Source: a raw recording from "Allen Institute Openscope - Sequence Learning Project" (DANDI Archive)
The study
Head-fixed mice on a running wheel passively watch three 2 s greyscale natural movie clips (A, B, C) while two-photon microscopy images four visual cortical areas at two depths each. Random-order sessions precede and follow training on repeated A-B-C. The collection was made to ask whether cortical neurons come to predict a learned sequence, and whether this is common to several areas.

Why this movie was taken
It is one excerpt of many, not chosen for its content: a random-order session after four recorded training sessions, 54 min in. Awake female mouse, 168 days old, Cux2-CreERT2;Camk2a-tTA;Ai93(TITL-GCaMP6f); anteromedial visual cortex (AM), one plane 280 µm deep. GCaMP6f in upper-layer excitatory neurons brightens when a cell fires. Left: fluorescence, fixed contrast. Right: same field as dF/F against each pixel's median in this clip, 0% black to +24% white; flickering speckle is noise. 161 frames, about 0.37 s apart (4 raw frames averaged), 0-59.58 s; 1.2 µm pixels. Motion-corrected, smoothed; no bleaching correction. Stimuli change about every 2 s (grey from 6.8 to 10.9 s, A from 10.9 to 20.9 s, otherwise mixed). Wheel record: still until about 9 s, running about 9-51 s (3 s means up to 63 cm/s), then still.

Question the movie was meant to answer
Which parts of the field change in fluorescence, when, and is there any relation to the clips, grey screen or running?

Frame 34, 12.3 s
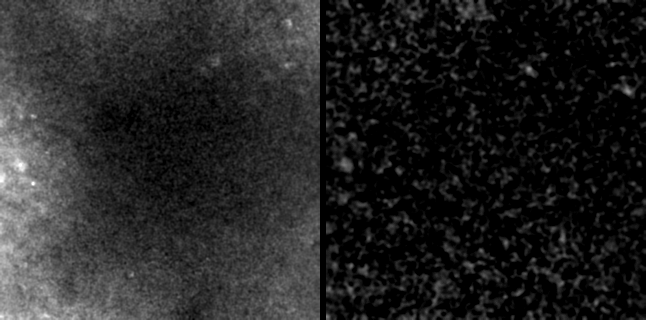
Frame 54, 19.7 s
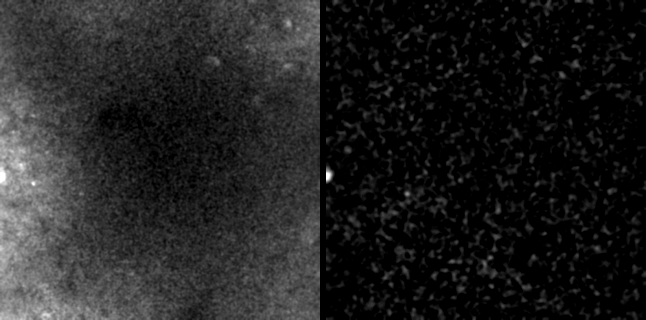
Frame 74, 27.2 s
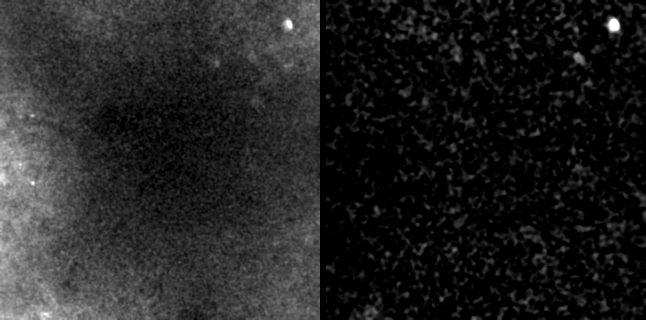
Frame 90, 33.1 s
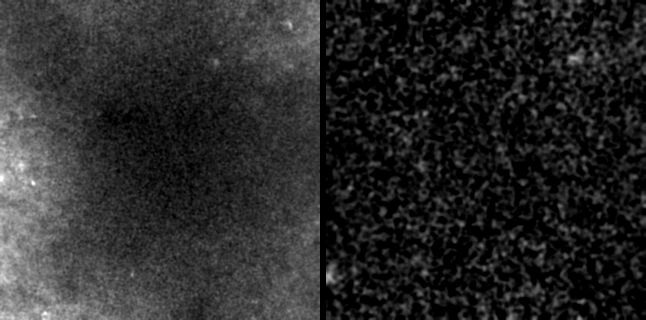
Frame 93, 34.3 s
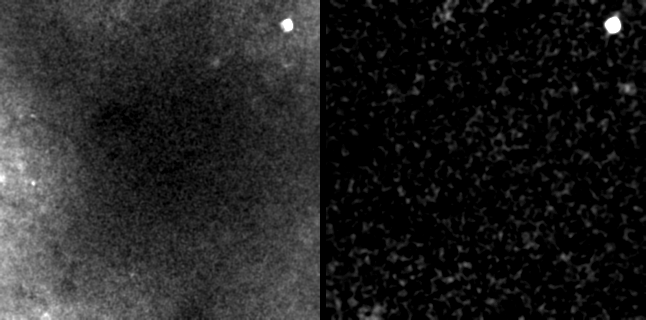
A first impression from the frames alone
The A-onset response may depend on what came before: clear after grey or A, weak or absent after C or B. Seen (notes and frames): this source rises clearly at 11.2 s (A after grey), 13.4, 15.3, 17.1 and 19.4 s (A after A), 29.0 s (A after grey) and 39.1 s (A after A). The 37.2 s rise (A after A) is weaker. The three As that followed a different clip were poor: weak at 25.3 s (after C), none after the onset at 34.9 s (after C), none at 48.9 s (after B). Five A repeats also show no obvious loss of response, although adaptation to repetition is common in sensory cortex. Inference: the cell may respond to a particular image transition, be suppressed by the preceding clip, or respond less when A follows C, the transition trained as A-B-C-A. The B-A failure does not fit a purely trained-transition account. The summary described the response as sensory and stable across preceding stimuli; this pattern questions that. The poor trials are few and come late, so drift or state could mimic it.

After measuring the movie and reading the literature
Neuron's clip-A response may depend on preceding clip
One neuron in a mouse higher visual area answered the start of clip A strongly in 12 of 13 showings after grey or A, but in none of 4 after clip B or C (two of those four were weaker responses, two were absent), over two recordings four days apart.

A neuron cut by the lower edge of the AM field fires briefly when clip A begins; no other onset brings a comparable rise. Does that response depend on what was shown just before?

The decisive tests cannot be run here: many A onsets per predecessor, eye position, the clip frames, and this cell before training. What follows is one cell, two movies, 17 A onsets.

Part of the first reading fails. The A at 24.9 s, after C, gave 7.0% raw dF/F, no smaller than two responses called clear. The A at 48.9 s, after B, is reduced, not absent. The A at 34.9 s, after C, is absent. Five A repeats show no loss. Taken alone this movie is weak: p = 0.012-0.024 one-sided, 0.067 two-sided once detrended, 0.16 two-sided without the 34.9 s trial, 0.10 from 24 s onward.

Another movie shows the same plane in the same mouse four days earlier. Texture registration predicted the cell at (306,256); an A-onset peak was found at (305,256). With the mouse still throughout, 5 of 5 As after grey evoked 11.3-16.0%, and the single A after C evoked 2.3%. Together, 12 of 13 grey- or A-preceded trials exceed 8.8% and 0 of 4 C- or B-preceded trials do. Pooled p is 0.001-0.008 across region sizes and measures, and 0.007 two-sided after detrending. By the plainer count of any response above all non-A onsets, it is 13 of 13 against 2 of 4, p = 0.044.

Focus, motion and frame averaging did not produce the misses: at the worst frame phase a normal response would still read 8.0 or 9.4%. The one-minute excerpts are a real limit, because they leave four test trials.

I put a true effect of the preceding stimulus on this cell at about 0.55; coincidence with ordinary failures, arousal or eye movement is the main rival. The weak A-after-A trial at 36.9 s, two seconds after a miss, fits that rival, and other A cells also miss trials after B or grey.

The mechanism is untested. Image difference at the cut (PMC2860500) or suppression by the previous stimulus (PMC9981605) would suffice. Learned suppression of the trained C-to-A step is poorly supported: 1 of 3 such trials responds and the untrained B-to-A step is weak too. A lenient screen of the four other movies (20 A cells) found no general rule.

The record reports no such result and no source paper was found. Nothing is claimed beyond this cell.

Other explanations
1. Ordinary trial failure, arousal, pupil or eye position, with context coincidental (about 0.40). For: 24.9 s C>A responds; 36.9 s A>A is weak 2 s after the 34.9 s failure, so a low-response spell is possible; from 24 s on the main movie alone gives p = 0.10. Against: 13 of 13 grey/A trials give a response above every non-A onset, 2 of 4 C/B trials do not. Whole-field brightness on the misses (+0.42, +0.57%) lies within that of hits (-1.12 to +0.67%), but this is no substitute for pupil data.
2. Learned suppression of the trained C>A step (about 0.06, part of the real-effect case). For: both absent trials are C>A in a trained mouse. Against: 1 of 3 C>A responds; untrained B>A is reduced too; no pre-training data.
3. Two-back context: grey>C>A (2 of 2 absent), grey>B>A reduced, C>C>A clear. Post hoc, cannot be tested here.
4. Motion, focus, edge cropping, frame averaging (below 0.03). In the earlier movie the cell is inside the field.
5. Running as sole cause (below 0.05): grey>A strong at 58 cm/s, C>A absent at 43 cm/s; no running in the earlier movie.

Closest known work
Nearest opened: PMC2860500 (keyword passages), ferret areas 17/18, anaesthetised multiunit: for 90 ms after a transition the population encodes the difference between current and previous image. Same: onset response depends on the preceding image. Differs: species, area, 250 ms luminance patterns, decoding. Left as new: only one awake mouse AM cell with natural clips, seen on two days.
PMC9981605 (passages): mouse V1, GCaMP6f, gratings; modelled best with adaptation to the preceding stimulus plus expectation.
PMC10849505 (passages): mouse V1 L2/3, multi-day ABCD training; no substitution error, but an omission response.
PMC12803279 (passages): V1 global/local oddball; separates stimulus-specific adaptation from global expectation.
PMC8397750 (abstract only): V1 natural-movie responses are episodic with gain unstable across weeks; bears on rival 1.

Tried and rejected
- Motion, focus, frame sampling as cause: rejected.
- Time trend: r with time -0.32 to -0.57 in the main movie. Slope -0.12%/s in the main movie, +0.10%/s in the earlier one, from grey/A trials. Not rejected for the main movie alone; does not account for the earlier movie's miss.
- General rule across cells: not found. Lenient screen of the 4 other movies kept 4, 9, 5 and 2 A cells; hit rates after B/C vs grey/A were 0.75/0.75, 0.70/0.67, 0.70/0.60, 1.0/1.0. It admits chance cells, and rec_16015600 has no C>A trial, so it is weak evidence of absence.
- Mixed single cells: PM (171,88) in this mouse gives 56, 62 after C and 64 after grey, 55 but also 8 after B; PM (43,300) gives 47, 92 after C, 67 and 16 after B, 15 after grey; (14,43) in another trained mouse gives 103, 63 after C, 72 after B, 74 and 12 after grey. They fail after B or grey too, so unreliable onset responses are common.
- Four other sources of the A map in the earlier movie were lower on C>A (12.0, 1.6, -1.1, 3.0), but the map was 5/6 grey>A trials and (105,158) also failed after grey: not counted for the claim.

